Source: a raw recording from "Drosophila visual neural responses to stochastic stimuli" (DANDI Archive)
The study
The authors image neurons of the motion-detection circuit in the optic lobe of living fruit flies during visual stimulation. They alter ion channel expression in single cell types to ask how the timing of excitatory and inhibitory inputs relates to the speed tuning of motion detection.

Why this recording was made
It is one of many in the collection, from a female control fly with no manipulation listed; other flies express the sodium channel NaChBac in Mi1. Axons of Mi1, excitatory medulla inputs to the T4 motion detectors, carry GCaMP6f (brighter when calcium rises). Two-photon imaging, 930 nm excitation, one grey fluorescence panel. The clip runs 0 to 59.69 s, 195 frames about 0.31 s apart, each averaging 4 raw frames (9257-10036 of 11369), so faster changes are blurred. Times assume 13 Hz; the series header says 3 Hz, taken to be an error. Stored frames appear already motion-corrected; black margins and jumps can remain. No bleaching correction, 1 px smoothing, fixed contrast, enlarged 2x. Scale, orientation and the stimulus shown are not recorded; horizontal stripes or uniform flicker are probably stray stimulus light. The clip was not chosen for its content and may be uneventful.

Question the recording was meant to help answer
How does calcium in unmanipulated Mi1 axons behave over time during visual stimulation?

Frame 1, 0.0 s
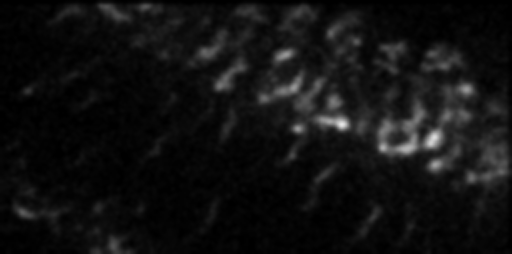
Mi1 neurons carry brightness-increase (ON) signals through the medulla, with one cell per visual column, so the array forms a map of the fly's view. In earlier work, photoreceptors drive L1, which releases glutamate when light dims; glutamate-gated chloride channels help invert that signal, so Mi1 depolarises to brightening. Removing the channel from Mi1 alone leaves its ON responses intact and blocking GABA receptors abolishes them, so the inversion is shared between several synapses (PMC6845231). Mi1 then excites T4 dendrites in layer M10 with acetylcholine, and T4 compares this input with differently timed excitation and inhibition from neighbouring columns to compute direction. Calcium entering Mi1 terminals is a useful, though slower, readout of that output. This control fly shows it without NaChBac, whose added sodium current could change its timing.

Here Mi1 arbors form a band of repeated clusters, probably one or a few columns each, with swollen varicosities and a branch curled into an open U. Thin, dim processes slanting away from the band are probably the neurites that connect arbors in different medulla layers; a second group of arbors lies at their far side. GCaMP6f is brightest in a few varicosities, but one frame cannot separate higher calcium from more indicator, a thicker bouton or better focus. Whether these terminals are resting or responding is therefore still open.

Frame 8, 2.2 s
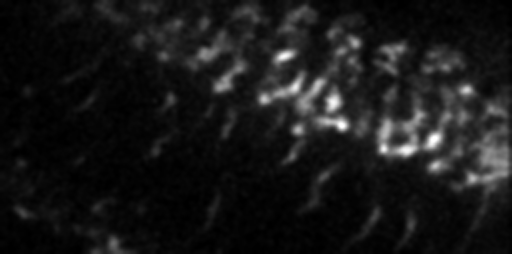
Mi1 calcium probably fell and then rose across many columns together. GCaMP6f fades in nearly all arbors from 0.3 to about 1.2 s, then climbs to above its starting level by 2.2 s, while the open U and neighbouring boutons keep their shape and place. If this is visual, dimming would raise glutamate release from L1, hyperpolarise Mi1 and close its voltage-gated calcium channels; brightening would lift that inhibition and let calcium back in, raising the excitation sent to T4. The fall shows the terminals held calcium above their minimum at the start, leaving room to signal in both directions.

The connecting neurites dim and recover too, which fits graded voltage spreading along the cell but also a small focus shift. Recovery is uneven: arbors at one end of the band gain most, while a few at the other end and in the far group stay dimmer than at first. That could reflect different parts of the visual map or a tilted movement of tissue; without the stimulus record, neither is settled.

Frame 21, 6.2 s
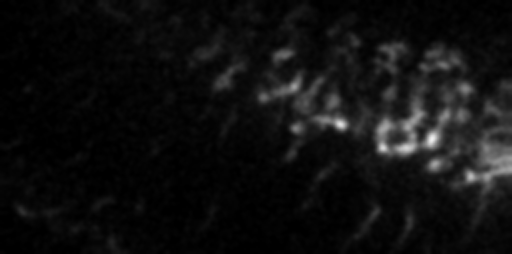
Mi1 terminals reach a calcium plateau at about 2.8 s, keep it to about 5.5 s around the U, but lose it earlier elsewhere in the map. From 4.3 to 5.5 s, GCaMP6f fades by roughly a third at the dimmer end of the band and more slightly in the far group, while the open U and its neighbours climb to their highest level yet. The arbor cluster beyond the U brightens by about half by 5.2 s. By 6.2 s that cluster has lost more than half, and the boutons between the two ends drop as sharply, leaving the U and its neighbouring bouton least affected, down by about a third.

Such opposite changes cannot come from one uniform rise or fall in light. If visual, neighbouring columns are probably seeing different brightness, so inhibition returns to some Mi1 cells about a second before others and T4 loses its ON excitation in sequence. The U now looks almost closed and some neighbouring arbors show altered outlines, so a tilted focus shift may contribute. The dimming of the slanting neurites alongside the arbors fits either explanation.

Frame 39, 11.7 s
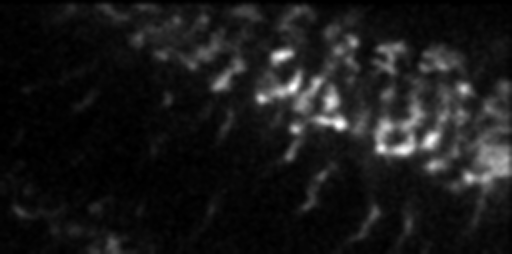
Neighbouring Mi1 columns now show calcium going in opposite directions, the strongest sign so far of local visual drive. By 8.0 s GCaMP6f has faded in the U and its neighbours. At 8.9 s the arbor cluster on the dimmer side brightens while the U stays low, and at 9.8 s the bar-shaped terminal between them nearly disappears. A small bouton right beside that bar stays bright, following the cluster instead, so it probably belongs to a different cell. Between 9.8 and 10.8 s the bar, its adjoining arbors and the U recover sharply; by 11.7 s nearly the whole band is bright.

The arbors fade and return with the same outlines, including the almost closed U, which weakens the earlier focus-shift explanation. The neurite below the bar brightens with it, as expected if voltage spreads along one cell. Probably L1 inhibition lifted at different times across columns, then widely, giving T4 staggered and then broader excitation. Without the stimulus record, this remains inference.

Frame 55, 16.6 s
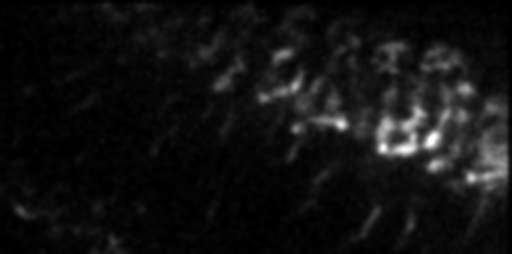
Mi1 calcium sags and refills twice, then splits between the two sides of the map. The U peaks at 12.0 s and the bar-shaped terminal at 12.6 s; both fall by 13.2 s, and brief surges at 13.8 and 14.5 s lift the U back to its peak and the H-shaped arbor beyond it well past its own. By 15.4 s the dimmer end of the band has lost about half its GCaMP6f signal and the arbor cluster beyond the bar about a quarter. The H and the bead above the U move the other way: from 15.1 to 15.7 s the bead doubles and the H gains two-thirds, with the U and the bouton next to it rising too. By 16.3-16.6 s the H and bead have collapsed, the bar has fallen by over a third, and the U returns to about its 15.1 s level.

The H and bead brighten so closely together that they probably belong to one Mi1 cell; because neighbouring boutons also rise, the U's membership is less certain. Probably brightness fell first in the dimmer end's patch of view while it lasted over the U's, so inhibition returned to Mi1 from one side and T4 lost excitation there first. The arbors keep their outlines, favouring calcium, although slight tissue movement may add to the final dimming.

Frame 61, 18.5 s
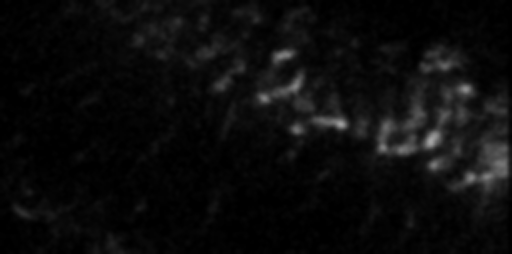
The Mi1 cell with the U now completes a fall that the dimmer side of the map began more than a second earlier. GCaMP6f in the U, the bead above it and the H-shaped arbor starts falling after 16.9 s, pauses at 17.8 s, then drops until the H nearly vanishes: by 18.5 s the U has lost over half and the H about three-quarters. The columns toward the dimmer end, which had already lost much of their signal by 16.3 s, show only small rebounds at 17.2 and 17.8 s. The bar holds with them, and the cluster beyond it reaches about two-thirds of its 14.8 s level before both fade with the rest of the band.

So inhibition probably returned to the dimmer side first and to the U's column later, with a brief partial lift on the dimmer side in between; T4's excitation would weaken in that sequence. GCaMP6f usually decays within a fraction of a second, so this stepwise fall probably follows a falling input rather than indicator lag alone.

The shared decline of H, bead and U allows one cell but does not prove it, because the bouton next to the U falls too. The U looks open again as its closing branch dims, so its earlier "closing" may partly reflect calcium. The neurites' near disappearance still leaves room for a focus shift.

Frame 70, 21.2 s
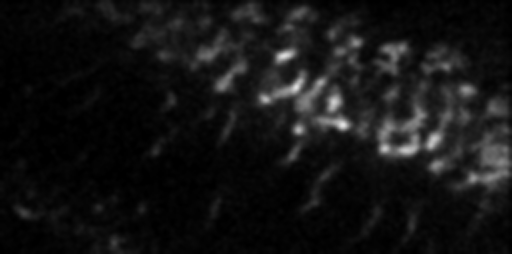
Mi1 calcium flickers up in a few arbors, falls back, then returns across most of the map together. From 19.1 to 19.7 s, GCaMP6f doubles in the H-shaped arbor and rises by about a third in the U and the bar's swollen end, while the arbor cluster beyond the bar and the small bouton beside it dip near 19.4 s. This early gain does not last: by 20.6 s the H and U are close to their trough again, and the arbor next to the H has faded to its lowest. Between 20.6 and 21.2 s the H, the U, the cluster, the small bouton and the bouton above the bar all climb steeply.

Broad rises of this kind also came near 1.5 and 11 s, so Mi1 calcium now appears to refill about every ten seconds. A repeating stimulus is the likeliest cause, lifting inhibition over much of the view at once and giving T4 broad excitation; the small 19.7 s flicker was probably a more local brightening.

The U's closing branch brightens in step with its base, supporting the calcium explanation for its closing. Several connecting neurites return with the arbors, so voltage spread and a small focus change both remain possible.

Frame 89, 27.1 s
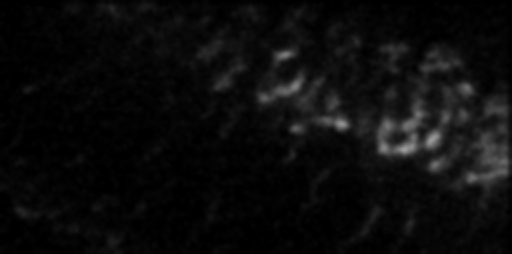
Mi1 calcium moves mostly in step across the map: one broad active period with two crests about three seconds apart, then a deep fall. GCaMP6f is high along nearly the whole band from 21.5 to 22.2 s, sags unevenly to 24.9 s, surges again at 25.2 s and collapses between 26.2 and 27.1 s. The connecting neurites and far arbors take part, while the tissue between stays dark, so stray light is unlikely. This is the third such collapse: the others came near 6 and 16 s. Mi1 therefore alternates between about five seconds of high and five of low calcium, as expected if a stimulus repeats every ten seconds. Probably it lifts and restores inhibition over much of the view, so T4 receives pooled more than staggered excitation.

Local differences persist. The small bouton beside the bar stops gaining by 20.9 s while the U keeps rising to 21.8 s. At 23.1 s the bar's swollen end stays bright while the U falls. In this collapse the dimmer end no longer leads.

At 26.2 s the U holds near its 24.0 s level while the H and bead drop below theirs. This weakens my one-cell reading, unless calcium clears faster in those upper arbors or focus shifted unevenly.

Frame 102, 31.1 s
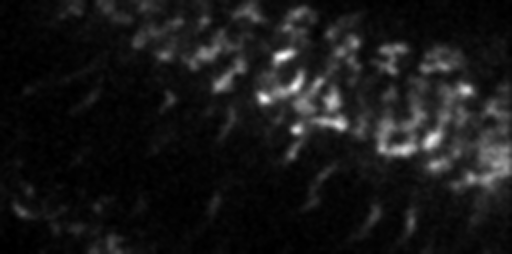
Mi1 calcium now pulses across much of the map, with a different set of columns leading each time. GCaMP6f jumps along nearly the whole band by 27.7 s, strongly in the U and the H, then loses much of that gain by 28.3 s. At 28.9 s the arbor cluster beyond the bar and the arbor beside the H recover most, while the U and the bar lag. After a trough at 29.8-30.5 s, when the dimmer end already edges upward as the arbor beside the H fades, the band surges by 31.1 s. The cluster and the bouton next to the U now exceed their 27.7 s levels, but the U's closing branch does not.

Probably L1's inhibition lifts broadly but unequally, so T4 receives repeated excitation whose balance between columns keeps shifting. Falls within about 0.6 s suit GCaMP6f decay after calcium influx drops. Neurites and far arbors rise and fall too, so brief whole-tissue focus shifts could add to the shared component, though they less easily explain the changing balance.

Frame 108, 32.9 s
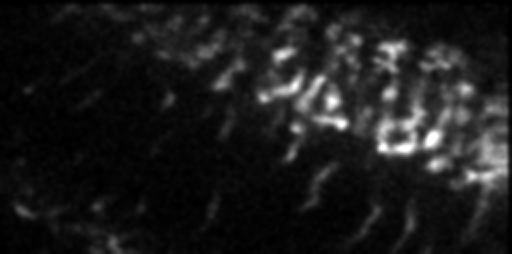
Mi1 calcium now shifts toward the U's column as the dimmer side of the map falls. From 31.1 to 31.7 s, GCaMP6f fades in the arbor cluster beyond the bar, the small bouton beside the bar and the dimmer end of the band, while the U holds or gains. After a shared dip at 32.3 s, the H, the bead and the U jump together by 32.6 s and stay high: the bead doubles and the H nearly does. The bouton above the bar gains about a third and the bar less, but the dimmer end barely recovers.

The joint dip and rise allows the H, bead and U to be one Mi1 cell, without excluding a shared input, because the bouton above the bar jumps in the same interval. Probably inhibition lifted around the U's column while persisting at the dimmer end, tilting T4's excitation toward that side of the view.

A dark margin at 31.4 s shows that the tissue moved slightly as the U's closing branch and a neurite at the band's brighter end sharpened. The branch then keeps rising with the U's base through 32.0 s, so calcium still explains most of its closing, with focal plane a possible addition. The jump at 32.6 s comes with steady outlines, favouring calcium.

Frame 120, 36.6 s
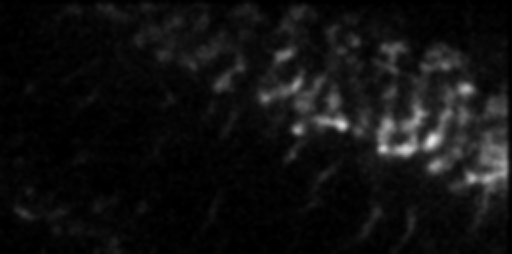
Mi1 calcium holds a broad plateau for nearly three seconds, then drains across the map from the dimmer end toward the U's column. GCaMP6f stays high in the U, H and bead until 35.4 s, but the dimmer end starts losing it by 34.5 s. By 35.4 s the arbor cluster beyond the bar has dropped too, while the U and H hold. The bar and its neighbours fall by 36.0 s, and the H and bead collapse at 36.6 s, when the dimmer end has stopped falling.

This repeats the order of the falls at 5.5-6.2 and 15.4-17.5 s, when the dimmer end also emptied one to two seconds before the U; only at 26 s did they go together. The falls themselves keep coming about ten seconds apart, so bleaching and random fluctuation explain them poorly. Probably a repeating stimulus dims the dimmer end's patch of view first, restoring inhibition there and withdrawing T4's excitation in sequence. Slower calcium clearance around the U could also contribute.

The connecting neurites fade in a similar order, as graded voltage predicts. The U outlasts the H and bead, again straining my one-cell reading; their thinner outlines at 36.6 s mean a focus shift could exaggerate the difference.

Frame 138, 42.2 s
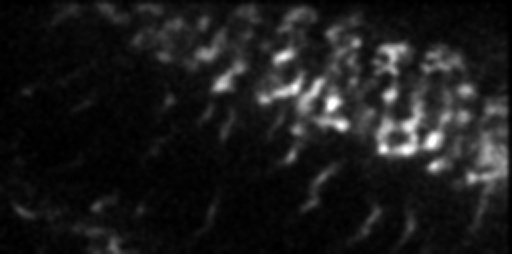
Mi1 calcium rebounds briefly, empties across most of the map, then returns in two steps with the balance between arbors changed. GCaMP6f jumps in the U, the H and the bar's swollen end at 37.5 s and sinks again within 0.3 s. This short pulse follows the fall much as the one at 27.7 s did, ten seconds earlier. The dimmer end and far arbors peak at 38.5 s. Nearly everything falls by 39.4-39.7 s, the bar's swollen end least. A partial recovery at 40.6 s sags by 41.2 s before strong surges at 41.5 and 42.2 s.

The new surge comes about ten seconds after the last broad rise, so even brief features of the calcium signal seem to recur with the cycle, which favours a repeating stimulus over internal fluctuation. Probably inhibition lifted widely but unequally, so T4's excitation returned with new weighting between columns. The bouton above the bar doubles from 41.2 to 42.2 s and passes the bar, which gains about a third, as does the small bouton beside it.

The H and bead now far exceed their 37.5 s levels, while the U only about matches its own. Different calcium handling along one cell could do this, but several neurites also reappear at 42.2 s, so a focus shift may contribute.

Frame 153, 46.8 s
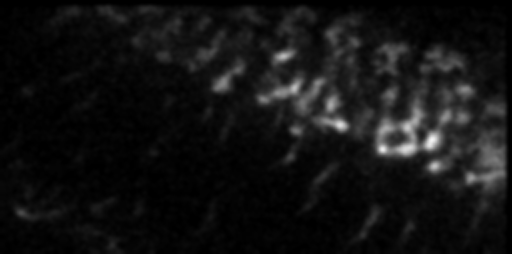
Mi1 calcium swings through a broad high with two dips, then drains fastest from the parts of the arbor farthest from the connecting neurites. GCaMP6f sags slightly at 42.8-43.1 s, mostly at the dimmer end, in the far arbors and in the bouton above the bar, and is high across the band at 44.0-44.3 s. A deeper dip follows: by 44.9 s the dimmer end has lost half and the U a quarter, before everything surges at 45.5 s to match or pass its earlier level. The H is already fading at 46.2 s while the U stays bright. By 46.8 s the H, the bead and the bouton above the bar have collapsed, but the U, the bouton beside it and the bar's swollen end lose much less.

The fall comes ten seconds after the last one, again as if a stimulus cycle had ended. Probably inhibition lifted broadly, faltered near 44.9 s and then returned, withdrawing excitation from T4. Because the split repeats across columns and resembles that at 26.2 and 36.6 s, it may reflect depth along the cells, with slower calcium clearance near the neurites, so it need not count against the U and H being one cell. Near-maximal brightness could hide part of the U's fall, and the faded neurites keep a focus shift possible.

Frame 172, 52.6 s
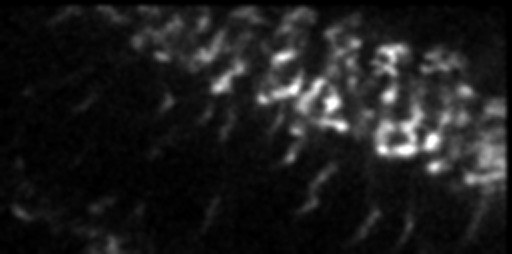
Mi1 calcium settles into a low of about four and a half seconds, broken by a local rise, then surges across nearly the whole map. At 47.7-48.0 s the arbor cluster beyond the bar doubles in brightness and the dimmer end rises with it, while the H keeps fading and the U does not join in: one side of the map is excited as the other empties. The cluster falls in turn, and GCaMP6f is lowest in most arbors at 48.3-48.6 s, with little recovery by 49.8 s. At 50.5-50.8 s the dimmer end, the cluster, the small bouton and the bouton above the bar gain, while the bar's swollen end eases. By 51.7 s the dimmer end has slipped back, with the U still low; at 52.0 s the H, bead, U and bouton above the bar jump together, peaking at 52.6 s.

Probably inhibition persisted, lifted twice on one side, then lifted broadly, restoring T4's excitation about ten seconds after its previous broad return.

The bouton above the bar gains before the bar and fell before it last time, supporting faster turnover in arbors far from the neurites. That also weakens my claim that the bouton and bar belong to separate cells: they could be different depths of one. The arbors keep their outlines, favouring calcium, although the neurites' sharp return could include some refocusing.

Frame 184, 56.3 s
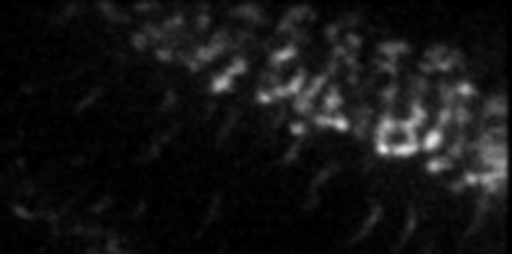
Mi1 calcium stays on a high plateau with two shallow dips, then drains unevenly. GCaMP6f falls across the band, far arbors and connecting neurites at 53.2 s, is back by 53.8 s and dips again at 54.5 s; these shared dips could be brief dimmings or momentary focus changes. From 54.8 to 55.4 s the band is steadily bright. The plateau is easing by 55.7 s. By 56.3 s the H, the bead and the bouton above the bar collapse, whereas the U, the bouton next to it and the bar's swollen end lose much less.

This is the same split as at 46.8 s, and it arrives ten seconds later, strengthening the idea that calcium turns over faster in the parts farthest from the neurites whenever the input falls. Probably a repeating stimulus dimmed again and inhibition returned broadly, withdrawing excitation from T4.

The neurites beneath the U stay visible as those below the bar fade more, so a uniform focus shift is unlikely, though a tilted one is not excluded. The small bouton beside the bar ends the interval near its 55.4 s level, still suggesting a separate cell.

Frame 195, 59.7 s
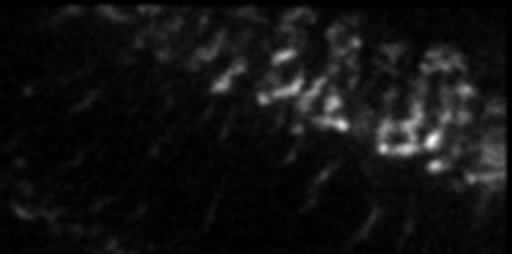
Mi1 calcium reaches a trough, surges across most of the map, loses much of that gain within about 0.3 s, then drains again in its upper arbors. GCaMP6f is low at 56.9 s. By 57.5 s the H, the bead, the bouton above the bar and the bar's swollen end brighten together, then dim by 57.8 s. A weaker hold lasts to 59.1 s; by 59.7 s the H, the bead and the dimmer end are low, while the U and its neighbouring bouton stay brighter.

Similar short pulses came at 27.7 and 37.5 s, each soon after the main fall, so this one probably belongs to the same ten-second pattern: inhibition lifts briefly and returns, giving T4 a short burst of excitation. The larger swings in the H again suit faster calcium turnover far from the neurites.

A dark margin and sharper neurites at 57.5 s show that the tissue moved slightly, so refocusing may add to the surge. The margin stays as the signal falls, however, so that sideways shift alone does not explain the pulse. The small bouton beside the bar fades by 56.9 s and stays dim, so its independence could partly reflect focus, weakening my separate-cell reading.

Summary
In earlier work, brightening reduced L1's glutamate release and, through glutamatergic and GABAergic inhibition acting at several synapses (PMC6845231), depolarised Mi1, which excites T4 column by column. Here GCaMP6f reports calcium across an array of Mi1 arbors that fill and empty about every ten seconds, roughly five seconds high and five low. Broad rises come near 1.5, 11, 21, 31, 42 and 52 s and falls near 6, 16, 26, 36, 46 and 56 s; this cycle carries about two-thirds of the band's variation. Faster surges ride on it, some at similar points of the cycle, such as short pulses at 27.7, 37.5 and 57.5 s. Columns also differ: one cluster brightened at 8.9 s and again at 48.0 s while the U stayed low, and at 15.4-15.7 s the U's side brightened as the dimmer end emptied. On average the U's columns run most of a second behind the cluster beyond the bar. Probably a repeating stimulus lifts and restores inhibition over much of the view, with local differences that change the balance of T4's excitation. Small tissue movement occurred, but sideways shifts did not track brightness.

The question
The movie answers this partly. Unmanipulated Mi1 terminals carry a strong calcium cycle of about ten seconds, with rises and falls over roughly 0.3-2 s inside it. A NaChBac fly from the same collection alternates on the same schedule, which favours a stimulus over an internal rhythm; clips from two other control flies show no clear ten-second cycle, so they may have seen other stimuli. Columns share the cycle but act partly independently: the dimmer end empties one to two seconds before the U at 5.5, 15.4 and 35.1 s, yet both fall nearly together at 26 s and late in the clip. There is no overall bleaching, though the bead's peaks double over the minute while the bar's fall by about a sixth, perhaps from slow focus drift. Without the stimulus record, response delay and speed tuning cannot be established, and focus shifts, near-maximal brightness and averaging limit timing. One control fly also cannot show what NaChBac changes.

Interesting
1. The upper arbors (H, bead) pass half of their fall 0.3-0.9 s before the U in all six cycles. Calcium channels or clearance may differ along one Mi1 cell, letting its layers signal at different speeds. Moderate confidence in the pattern, low in the cause: cell identity and tilt are unresolved. Label single Mi1 cells with GCaMP6f and a calcium-insensitive marker, then image several depths during flashes.

2. The U's columns lag the cluster beyond the bar by about 0.8-1.2 s in five of six cycles, with a step in timing between the bar's and the U's columns. Light reaching neighbouring patches of view in turn could do this. Moderate confidence in the lag, low in the cause. Map receptive fields, then cross-correlate each column with the recorded stimulus, repeating in darkness.

3. Calcium at the first frame can still fall, and the U stays visible through most troughs. In earlier work, activating L1 lowered Mi1 calcium in layers 8-10 (PMC6079023), so Mi1 may release acetylcholine tonically and signal dimming as well as brightening to T4. Low confidence, because GCaMP6f intensity is not absolute calcium. Image acetylcholine at T4 dendrites during steady light, dimming and brightening.

